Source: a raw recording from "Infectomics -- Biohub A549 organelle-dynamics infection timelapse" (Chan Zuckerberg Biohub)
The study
Live human A549 lung adenocarcinoma cells carrying a fluorescent organelle reporter are imaged in 3D over time on Mantis, a combined label-free and light-sheet microscope, uninfected or infected with Zika or dengue virus. With this marker the record lists uninfected and dengue (MOI 5) fields.

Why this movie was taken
It is one of 12 uninfected control fields (wells A1 and A4; this is A1), with no virus or vehicle added, for comparison with infected wells. Top panel: TOMM20 (mitochondria, green), a light-sheet projection that may not span the cells' whole depth; gamma 0.7, fixed contrast, brightest parts can saturate. The archive lists a viral sensor (magenta), but this well shows only background there, so its cells appear to lack it. Bottom panel: label-free phase of the same field, one plane. 0.168 µm per pixel. 33 frames, 24.9 min apart, from 5 to 18.3 h after the other wells were infected. Frames 5-6, 13 and 15 are empty in the archive and shown black. Bleaching, drift and focus are uncorrected. Fields of one well may overlap. The field was not chosen for what it shows.

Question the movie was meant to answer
Without virus, how do the mitochondrial signal and the cells' shape, position and number behave over about 13 h?

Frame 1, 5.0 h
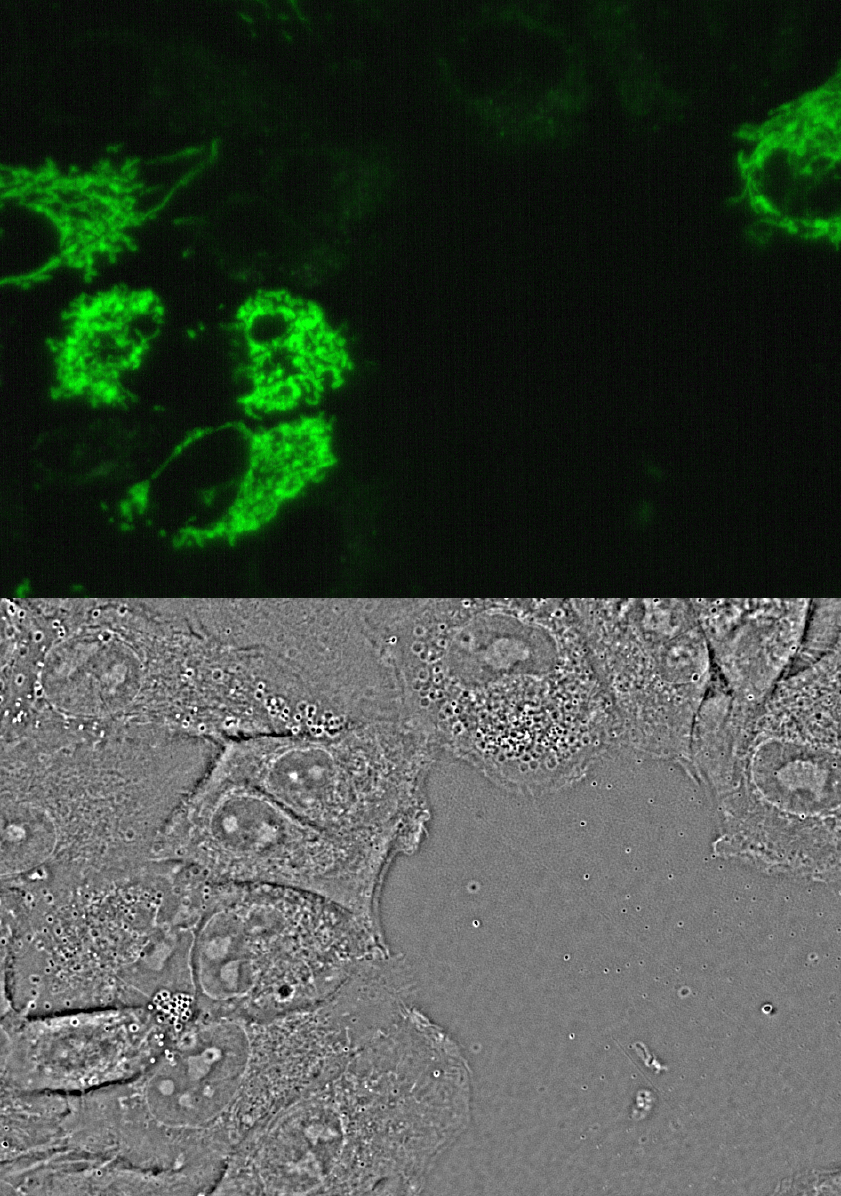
These are A549 cells, a lung adenocarcinoma line with alveolar type II-like traits, growing as a patchy sheet around bare substrate. TOMM20 is an import receptor on the mitochondrial outer membrane, so the reporter outlines a network that normally makes ATP, fuses, divides and travels along microtubules. Dengue is known from other work to alter mitochondrial shape and antiviral signalling at this membrane; this uninfected well shows how much the network and cells change through growth, migration, division and imaging alone.

At 5.0 h the cells are attached, spread and in interphase: nuclear outlines are intact, nucleoli are prominent, and no cell is rounded for mitosis. Only about five cells carry strong TOMM20 signal while their neighbours are nearly dark, so reporter level varies greatly between cells, probably from uneven expression, although a limited projection depth could contribute. In the bright cells, short, interwoven tubules crowd around or beside the nucleus, and one cell sends mitochondria in thin strands into a tapering extension. Cells bordering the gap spread thin, organelle-poor lamellae, with ruffled margins in places, as expected of motile edges. One cell beside the gap is packed with refractile vesicles, possibly lipid droplets or lamellar bodies, so vesicle load also varies without virus.

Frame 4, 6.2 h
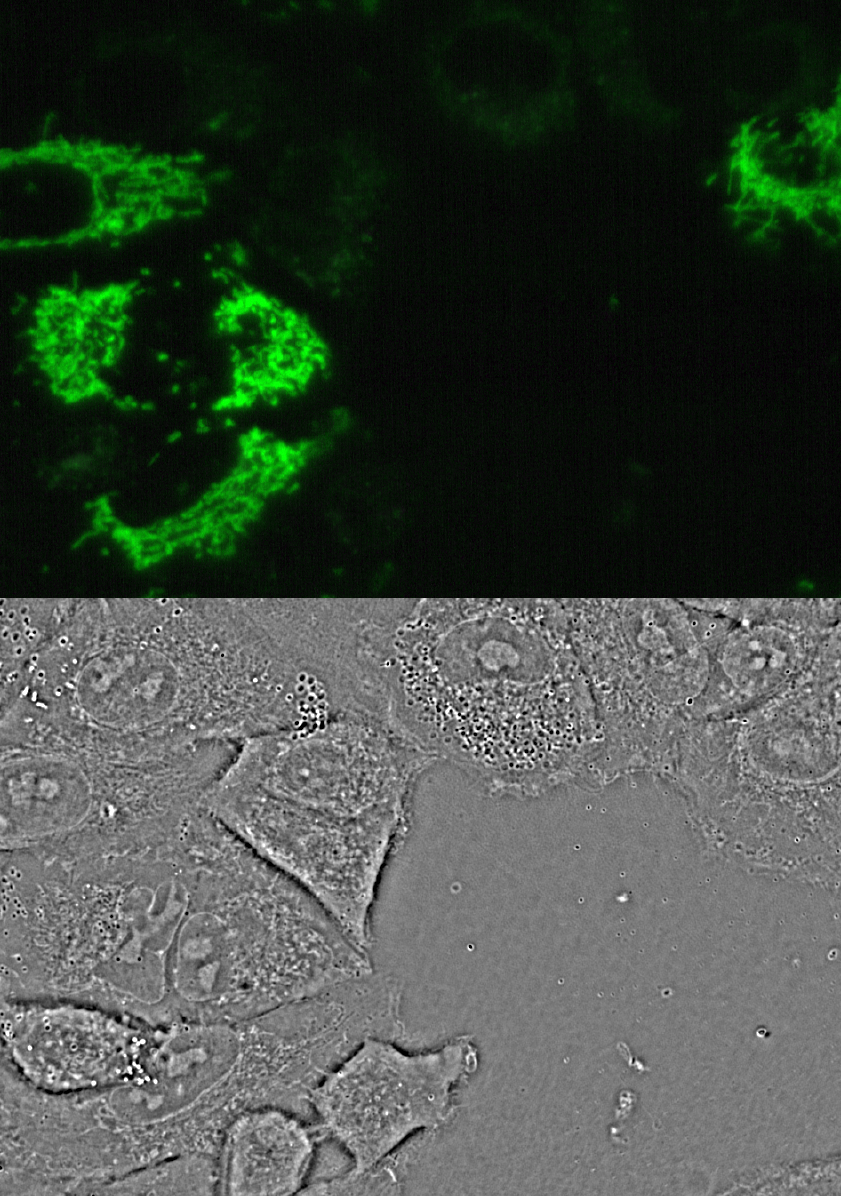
The sheet is proliferating as well as rearranging: the cell bordering the lower part of the gap has very probably divided. It was still spread, with a visible nucleus, at 5.4 h, had rounded up by 5.8 h with retraction fibres left on the substrate, and by 6.2 h two smaller cells, still joined by a narrow bridge, occupy its place. One is already angular and ruffling toward the gap, while the other is still rounded. Condensed chromosomes and a furrow were not caught, and its TOMM20 is too faint to show how mitochondria were shared out. Beside the far cell, another cell is compact and thick-edged at 5.4 h but flat by 5.8 h, around a nucleus with nucleoli; it may be finishing an earlier division or simply relaxing.

In the bright interphase cells, mitochondria have been repositioned but remain tubular. The lowest network loses its thin strand around the nucleus, leaving short pieces there and a crescent on the gap side; fission, retraction or a shift out of the projected depth could explain this. Mitochondria in the far cell across the gap now radiate outward, probably along microtubules. The neighbouring gap-edge pair has pulled into a taut wedge, suggesting actomyosin contraction.

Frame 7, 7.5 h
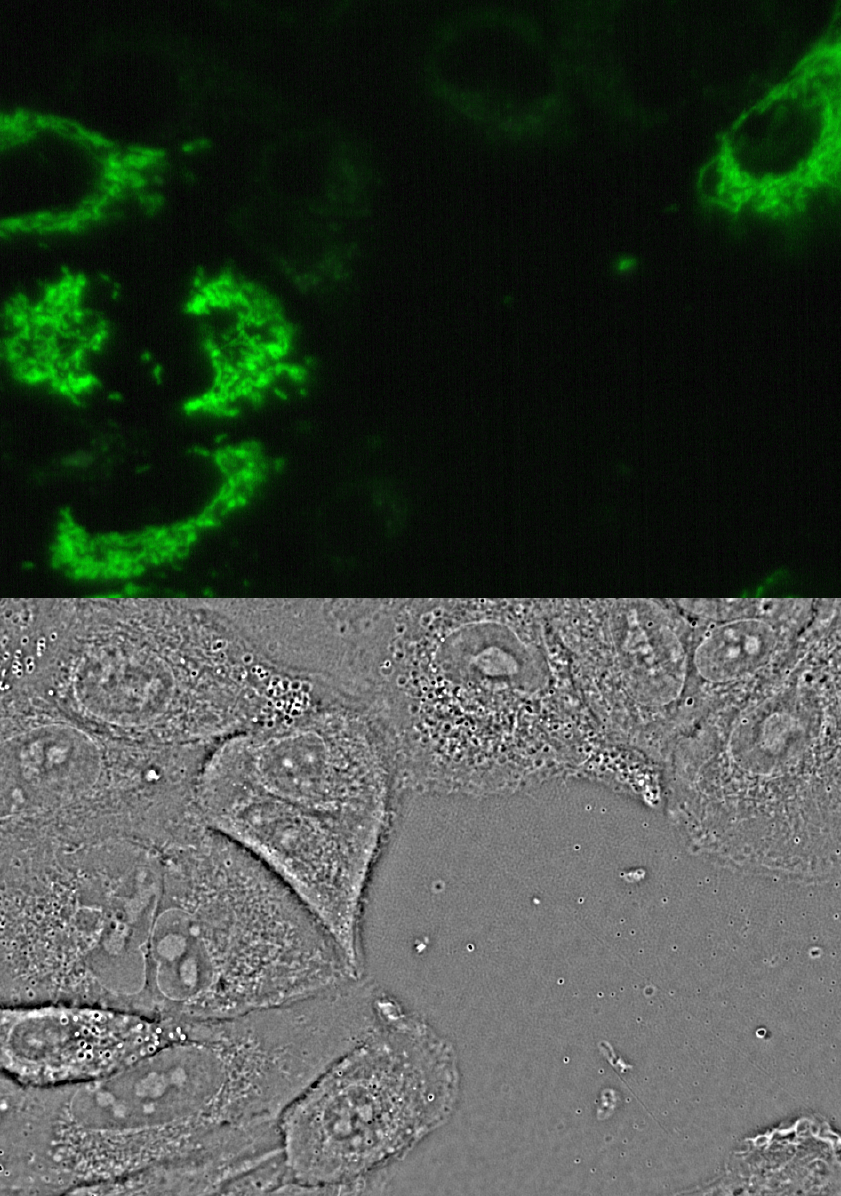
The likely newly divided cells have moved on to interphase spreading. Where the angular, ruffling cell stood, one cell now has a visible nucleus with nucleoli and a broad lamella curving into the gap, which fits mitotic exit, rebuilt nucleoli and Rac/Arp2/3-type actin protrusion. Its rounded partner is no longer in view. A thin, straight strand runs from the rear of the visible daughter to the field edge, so the partner has probably moved beyond it; the strand could be a stretched intercellular bridge or a retraction fibre. With the two preceding time points empty, the order of these steps is unknown.

Mitochondria in the bright cells stay tubular but look gathered closer to the nuclei. The far cell's radiating tubules are replaced by a denser ring around its nucleus, and the lowest crescent loses its faint gap-side extension. Transport along microtubules could do this, but the fluorescence is slightly soft here, and defocus could merge or hide thin tubules. The compact, refractile cell has lengthened into a spindle with a visible nucleus, so it is re-spreading. Another ruffling cell is entering the gap from its far lower side, while the wedge-shaped pair stays taut.

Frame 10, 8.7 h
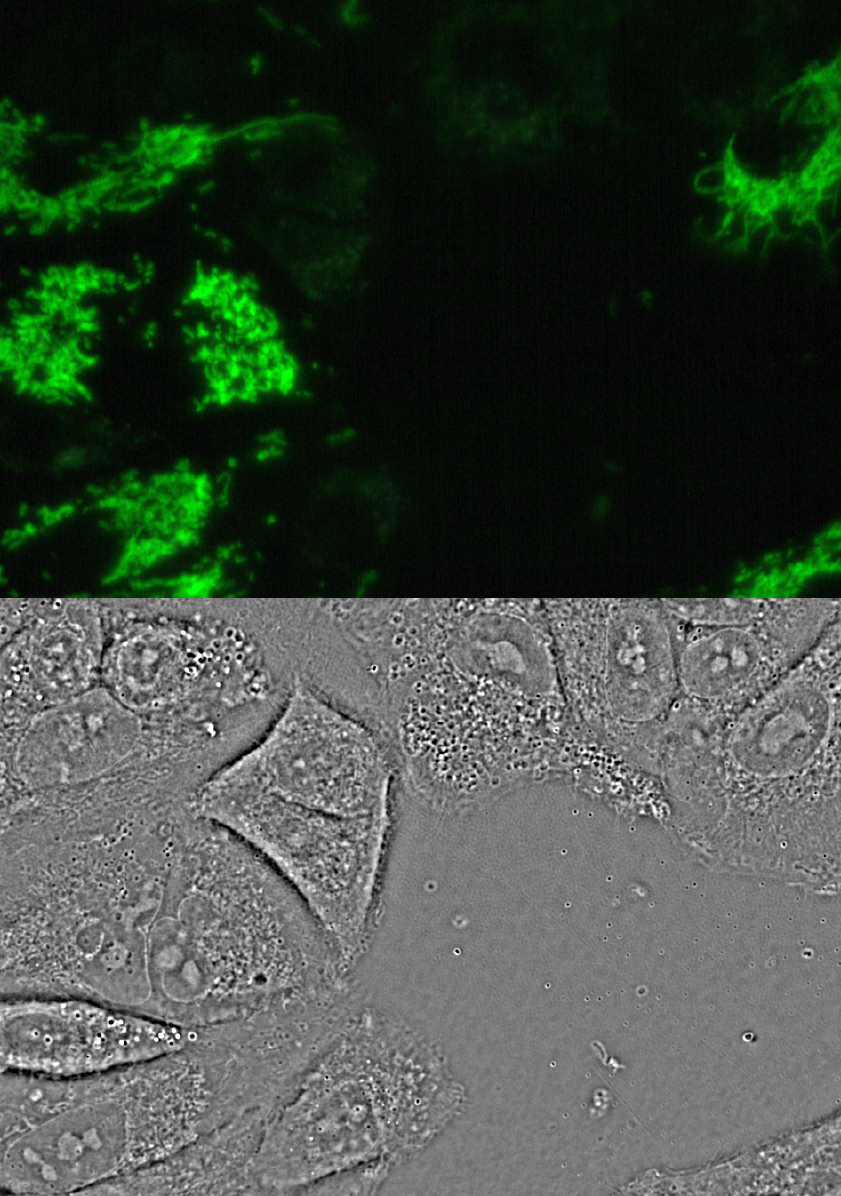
The vesicle-rich cell above the wedge-shaped pair divides, this time with its chromosomes in view. Spread at 7.5 h, it is a dome with a central chromosome mass, probably near metaphase, by 7.9 h, and two round daughters by 8.3 h. By 8.7 h both are flattening around visible nuclei, so spindle disassembly and renewed adhesion are probably under way. Both inherit vesicles, but TOMM20 is too dim to show mitochondrial partitioning.

The bright cell beneath the daughters stretches its mitochondria step by step into a long strand toward the wedge pair, probably by kinesin transport along microtubules. The lowest cell's nucleus shifts away from the gap, and its crescent becomes a compact patch on the nucleus's gap side. The wedge pair gains a fourth corner with concave edges, indicating tension between adhesions.

The far cell's tubules radiate again; since tubules sharpened in most bright cells by 7.9 h, the denser ring at 7.5 h was probably partly defocus.

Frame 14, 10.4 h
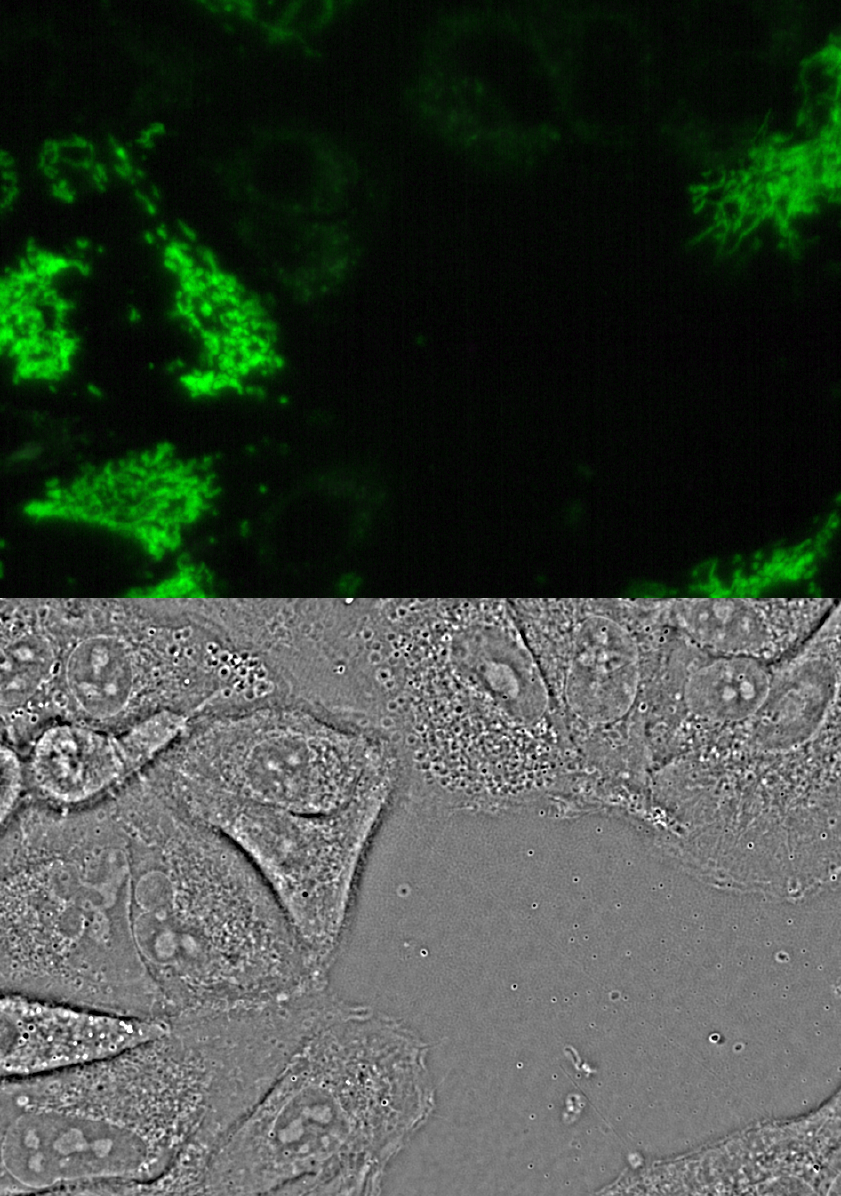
The bright cell beneath the earlier daughters has very probably divided, giving the first view of mitochondrial inheritance here. It was still spread at 9.6 h, its strand toward the wedge pair withdrawn, but two rounded cells occupy its place by 10.4 h, one cut by the field edge and the other trailing a tapered tail. Both carry TOMM20, in short pieces circling a dark centre in the visible daughter, so each received mitochondria. Their sparse signal does not show loss, as rounding could lift mitochondria out of the projected depth. The spindle and furrow fell in the unrecorded gap.

Neighbours seem to use the freed space: the upper wedge cell flattens, exposing its nucleus, while the lower stays taut, and the bright cell below extends mitochondria toward the new daughter, probably along microtubules. The earlier daughters have spread, with distinct nucleoli.

The far cell's tubules fan into its lamella, while the lowest cell draws peripheral mitochondria into a compact wedge.

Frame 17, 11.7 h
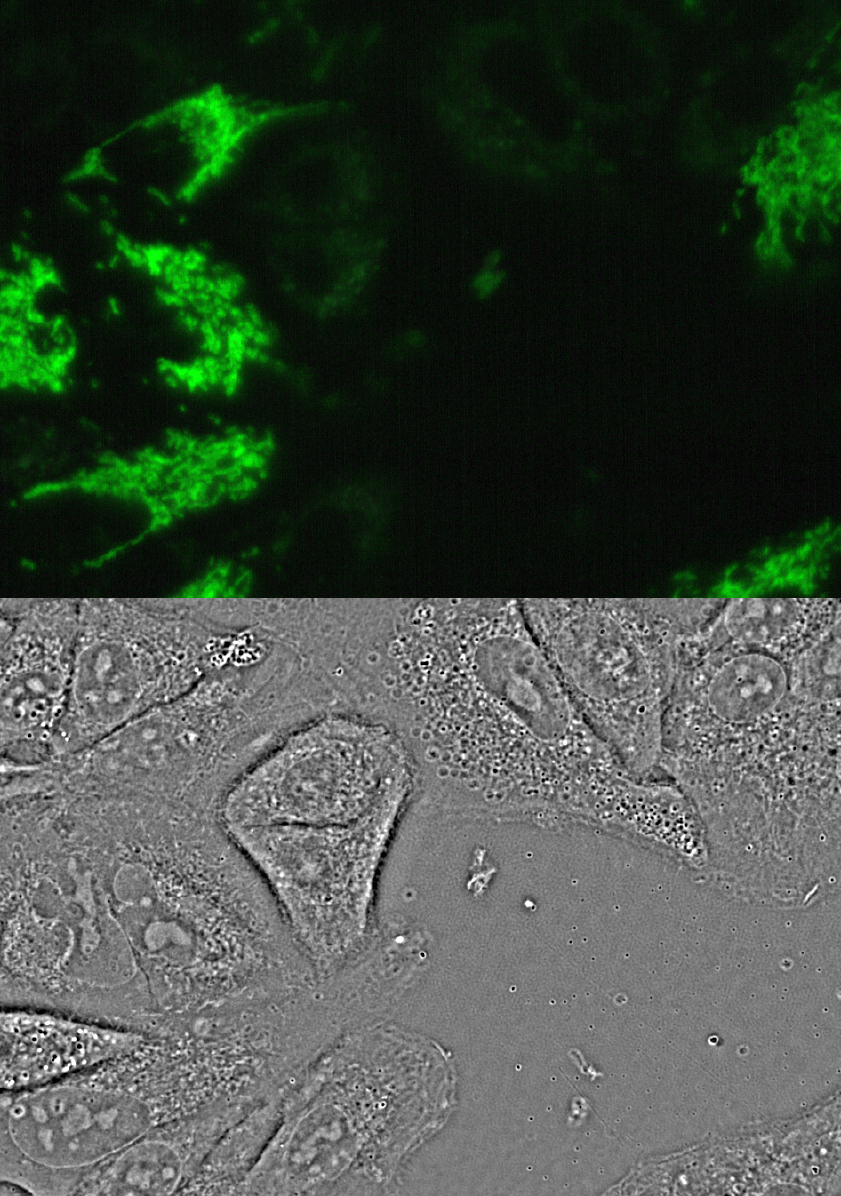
The visible new daughter has gone from rounded to spread within about 50 min, consistent with mitotic exit, renewed adhesion and interphase microtubule regrowth. By 11.2 h a flat cell with nucleoli lies where its tapered tail was. The sparse TOMM20 pieces are replaced by a bright network beside the nucleus, which by 11.7 h sends strands in several directions. This recovery favours mitochondria having been out of the projected depth during rounding, rather than lost. Its sister can no longer be identified.

As the daughter spreads, the upper wedge cell withdraws its broad side and the pair becomes compact and steep-edged, probably by actomyosin contraction, so its use of the freed space was temporary.

The lowest cell's mitochondrial wedge opens into two arms cradling the nucleus. The far cell's broad fan narrows to a denser network, although one thick strand still reaches deep into its lamella; both networks stay tubular. The vesicle-packed cell above the gap pushes a vesicle-filled lobe along the margin. Between the lowest cell and the gap-edge cell, another cell is moving in from outside the field, its nucleus first visible at 11.7 h. A refractile clump lies against the wedge tip at 11.2 h, and a faintly fluorescent fragment lies over the gap at 11.7 h; both are probably loose debris.

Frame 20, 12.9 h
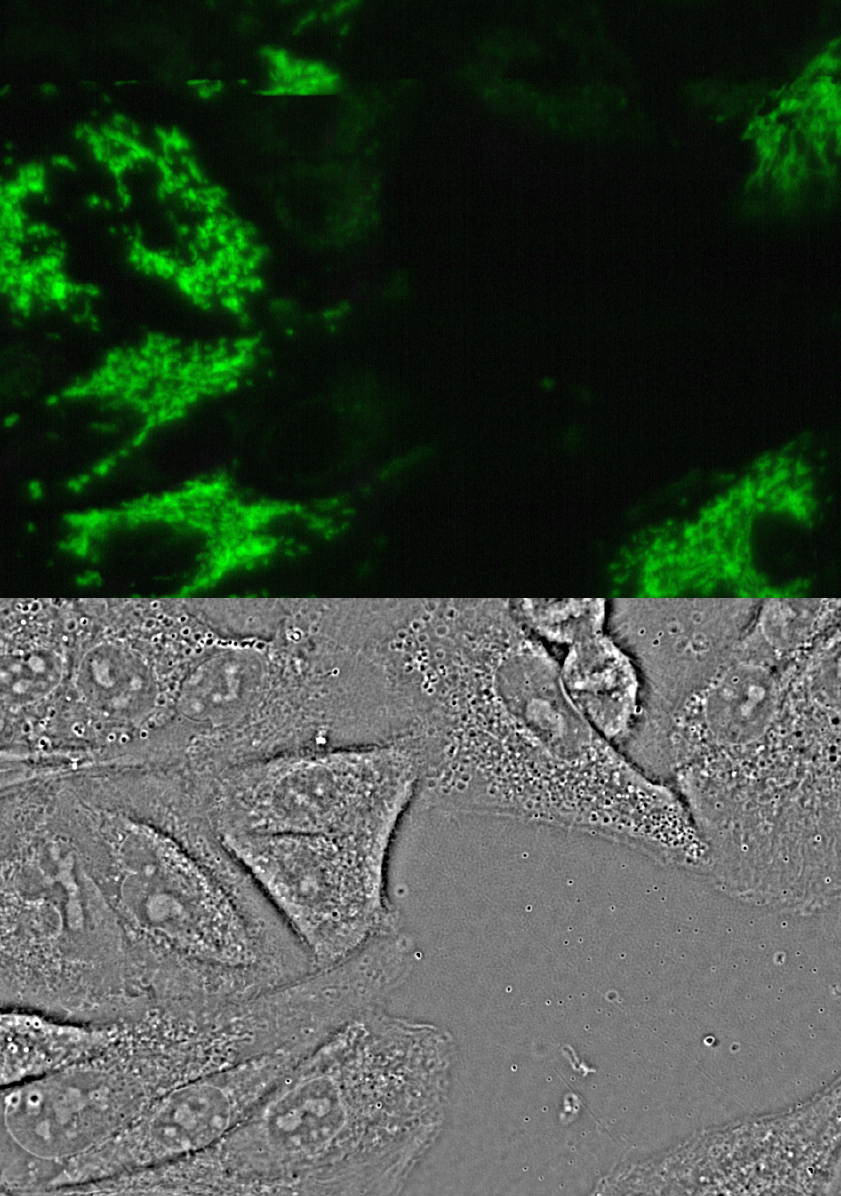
The sheet adds a fourth probable division: the cell wedged beside the vesicle-packed cell has very likely just divided. It was still spread with a visible nucleus at 12.1 h, had pulled in and thickened by 12.5 h, and by 12.9 h two rounded, refractile bodies meet at a narrow waist, consistent with late cytokinesis. Its retreat bares substrate beside the neighbours. TOMM20 there is too dim to follow inheritance.

The bright daughter from the previous division migrates along the upper side of the wedge pair toward the vesicle-packed cell, its nucleus travelling about 17 µm in 75 min. Through 12.5 h most of its mitochondria lie ahead of the nucleus. The cell entering beside the gap-edge cell also advances, by about 13 µm. The wedge pair's edges have become concave again, so tension between its corner adhesions persists. Next to it, the bright cell whose mitochondria form a crescent, from here on the crescent-bearing cell, narrows to a steep-edged spindle, probably by contraction.

The bright networks persist, with mitochondria still around the nuclei, but their jump of about 12 µm and sharp break at 12.9 h come from acquisition, since the phase cells barely moved. Shorter, beaded mitochondria in that frame are therefore weak evidence for fission. The fluorescent fragment over the gap is gone by 12.1 h, so it was probably loose debris.

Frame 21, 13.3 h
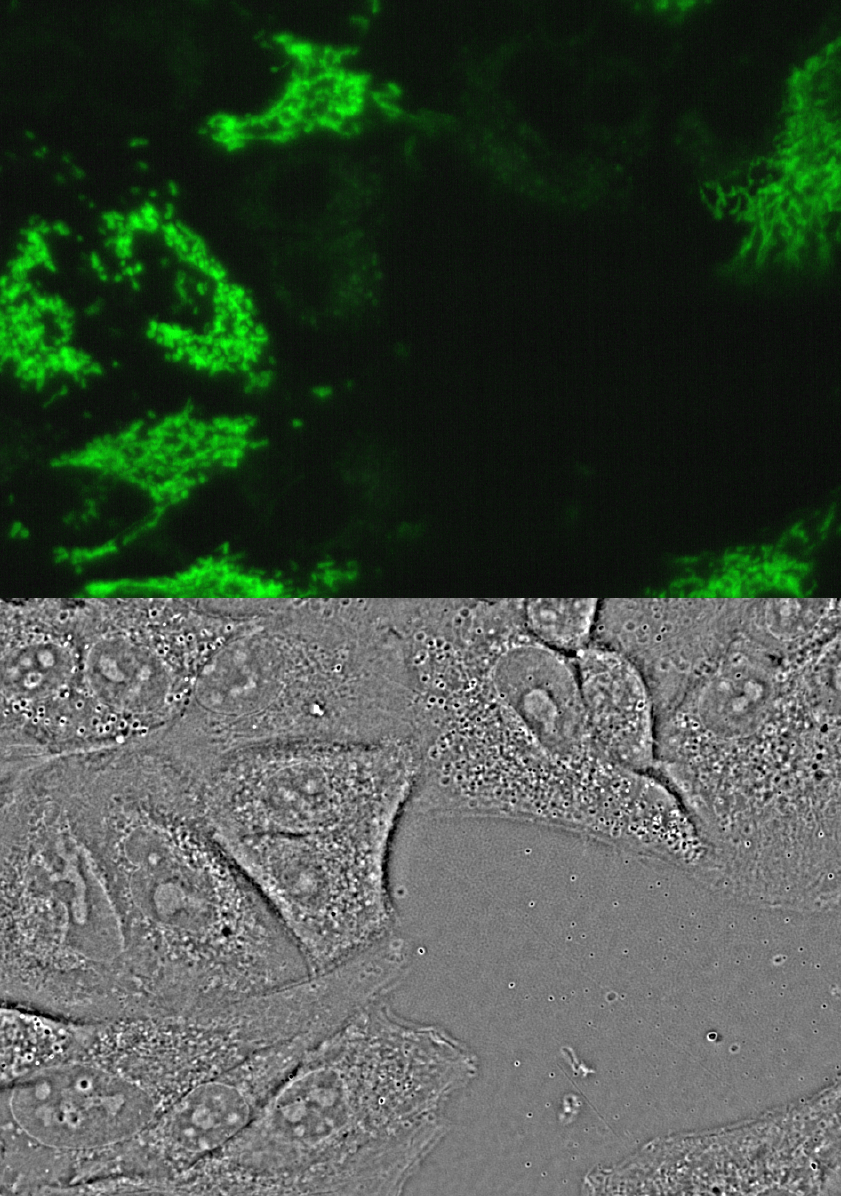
The fourth division has now resolved into two flattening daughters. The rounded bodies beside the vesicle-packed cell have lost most of their refractility within 25 min. Both show grainy interiors with probable nuclear outlines, and a tight boundary separates them. This fits renewed adhesion and cortical relaxation after cytokinesis. The lower daughter lengthens along its neighbour, covering much of the substrate bared during rounding.

The crescent-bearing cell reverses its narrowing: its steep edges fade and its cytoplasm broadens back toward the wedge pair, so the contraction was transient. Its mitochondria curve around the nucleus and many at the edge of the network look like short rods, as in the cell beside it, while the far cell shows long, sinuous tubules. A shift from fusion toward fission could explain this, but no splitting was resolved, and the traceable pieces in the two crowded cells are no shorter than at earlier times. Fragmentation is therefore not established.

The wedge pair holds its concave edges, and the cell below pushes a folded, ruffling margin slightly farther into the gap.

